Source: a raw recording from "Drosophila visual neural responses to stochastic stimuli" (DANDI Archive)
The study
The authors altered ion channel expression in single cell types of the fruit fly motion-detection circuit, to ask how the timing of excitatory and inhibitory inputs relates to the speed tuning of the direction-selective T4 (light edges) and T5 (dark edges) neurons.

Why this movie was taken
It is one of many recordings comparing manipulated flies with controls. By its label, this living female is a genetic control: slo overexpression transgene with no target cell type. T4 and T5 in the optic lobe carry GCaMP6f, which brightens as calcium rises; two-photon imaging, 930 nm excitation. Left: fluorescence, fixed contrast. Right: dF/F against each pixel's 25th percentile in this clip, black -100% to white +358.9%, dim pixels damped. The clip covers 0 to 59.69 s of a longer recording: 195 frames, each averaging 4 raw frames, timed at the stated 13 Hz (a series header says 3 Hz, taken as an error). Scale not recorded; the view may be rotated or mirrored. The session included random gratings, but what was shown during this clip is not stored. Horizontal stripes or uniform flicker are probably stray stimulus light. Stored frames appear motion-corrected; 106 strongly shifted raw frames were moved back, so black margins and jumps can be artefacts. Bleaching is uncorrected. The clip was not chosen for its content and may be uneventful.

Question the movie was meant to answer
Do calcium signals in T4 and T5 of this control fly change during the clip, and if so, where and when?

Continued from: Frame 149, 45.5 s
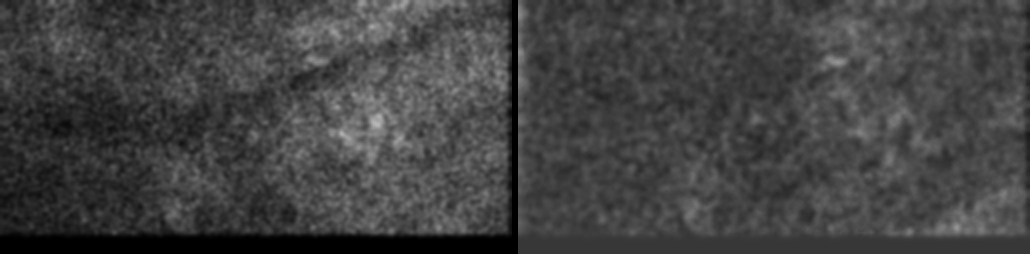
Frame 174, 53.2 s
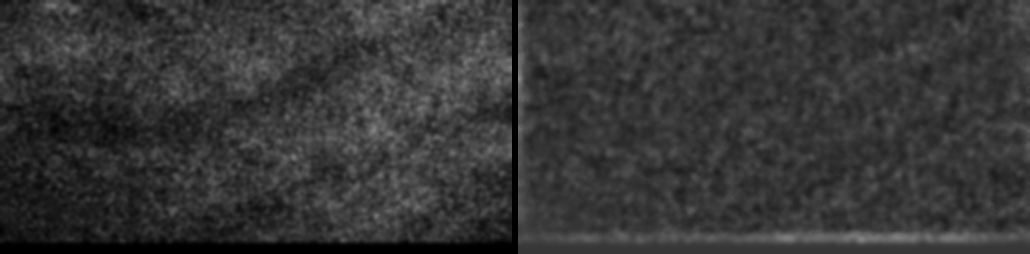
T4 and T5 produce a calcium response that sweeps toward the far end, followed by a local one, and are back near rest by 49.2 s. The weak scattered rise of 45.5 s strengthens at 45.8 s on both sides of the band and in the corner at the opposite end. The brightest sites then shift toward the far end. A patch in the lower territory is strong at 46.2-46.5 s, lies further along at 46.8 and 47.1 s, and a spot reaches the far-end margin at 47.4 s. A cluster in the upper territory brightens as this passes. The bands barely move, so successive groups of processes become active, as at 32.3-35.4 s and opposite in direction to 11.7-16.3 s. Motion crossing retinotopic positions is the likeliest cause.

From 47.1 s a short, neurite-like segment lights up across the band, directly opposite the upper cluster, and this pair stays in place until about 48.6 s. It resembles the stationary pairs of 22.5 and 38 s, although focus may shape the segment.

A faint streak across the band at 50.8 s is too weak to call a response. The uniform excess also fades to about zero by 52 s. The continued quiet to 53.2 s probably means little effective motion drive.

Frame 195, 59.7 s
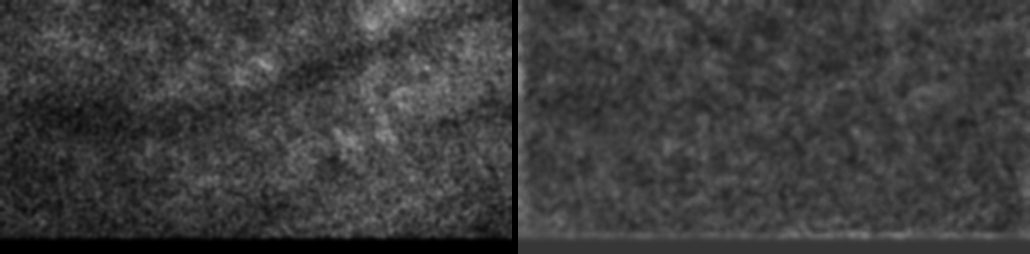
T4 and T5 stay near rest until 56.6 s, then produce one more local calcium response that is over by 59.4-59.7 s. It begins with a weak rise in the far lower corner at 56.9 s. A compact cluster in the upper territory follows at 57.2 s, is strong and forked by 57.5 s and peaks at 57.8 s, with a patch at the far end of that side. A neighbouring spot along the band, away from the far end, joins at 58.2 s and outlasts the cluster to 59.1 s. A thin neurite-like segment across the band comes and goes between 57.5 and 58.8 s with little dF/F, probably from focus. The bands stay recognizable and the brain shifts little, so calcium entry followed by clearance fits best. The order, from the far end inward, resembles the 8.3-10.5 s response, though over a shorter stretch.

No comparable partner lies directly opposite this cluster, so matched pairs are not a general rule. The spots left at 59.7 s have little dF/F and are probably resting processes.

Over the clip, T4/T5 calcium does change, in brief local bouts separated by seconds of quiet, some of them advancing along the neuropil. Moving stimuli would explain that, but no stimulus record confirms it.

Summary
T4 and T5 combine spatially offset, differently timed excitation and inhibition, so preferred motion depolarizes them and opens calcium channels; GCaMP6f reports the resulting calcium. In this control, quiet periods (0.6-8.0, 16.9-21.2, 28.6-32.0, 40.3-43.7 and 49.2-56.6 s) alternate with bouts of raised calcium.

In several bouts, activity advances along the neuropil. It moves from the far end toward the opposite end at 8.3-11.1, 11.7-16.3 and, more weakly, 24.0-27.4 s, then in reverse at 32.3-35.4 and 45.5-47.4 s, taking about two to five seconds to pass. Other bouts stay in place, often as a pair across the weakly labelled band: 21.5-23.4, 36.9-39.7 and 47.1-48.6 s. A last bout at 56.9-59.1 s starts at the far end and spreads a short way. The rises near 13.2 and 33.8 s are the most widespread. The 37 s pair fades with a half-time of about half a second, as expected when input stops, calcium is cleared and GCaMP6f decays.

T4/T5 neurons are retinotopically organized (PMC8769539), so moving edges or gratings crossing visual space probably cause the sweeps. The brain shifts during several bouts, so focus affects some amplitudes and shapes, especially the crisp segments near 25 s. The bright strip at 14.5-16.3 s fades smoothly and is more likely active neurites. A small uniform excess between bouts is probably stray light or out-of-focus glow.

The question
Yes: calcium in the labelled T4/T5 population changes, in local patches on both sides of the band and at both ends of the field. The best evidence is the ordered rise at 8.3-10.5 s, the patch at 32.3 s and the sweep at 45.8-47.4 s, all with the bands nearly in place, and the parallel fall of the 37 s pair. The frames at 0.0 and 59.7 s give the resting contrast. The frame at 37.2 s shows a strong response but includes movement; 14.5 and 26.5 s are less certain.

Three other control flies (two with this label, one CT1-driver control) show sweeps at nearly the same times, near 12-14, 24-26, 33-36 and 46-48 s, with the same reversal between the first two and last two. Such shared timing points to a common stimulus sequence rather than each fly's own activity.

The movie cannot separate T4 from T5, identify layers, name the stimulus, or compare this control with manipulated flies.

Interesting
1. Sweeps reverse direction between the first and second half minute, and other controls share this. Confidence is high that activity travels and moderate that a moving stimulus drives it. A stimulus log, with edge direction and speed varied, should reorder activation or recruit differently tuned cells.

2. Clusters often brighten in pairs on opposite sides of the band (22.5, 24.6, 37.8 s) and fall together by 40.3 s. They could be processes at one retinotopic position in two strata. Confidence is moderate to low, because the 57.5 s cluster has no direct partner. Mapping receptive fields on both sides with local moving edges, with T4 and T5 labelled separately, would test this.

3. Several bouts overlap with brain movement (12.6, 25.2, 33.5, 37.5 s). Besides focus artefact, the fly's own movement might modulate these neurons, or the stimulus might drive both. Confidence in any biological link is low. Volumetric imaging with a calcium-insensitive reference marker and behaviour tracking, in darkness and with gratings, would separate these.

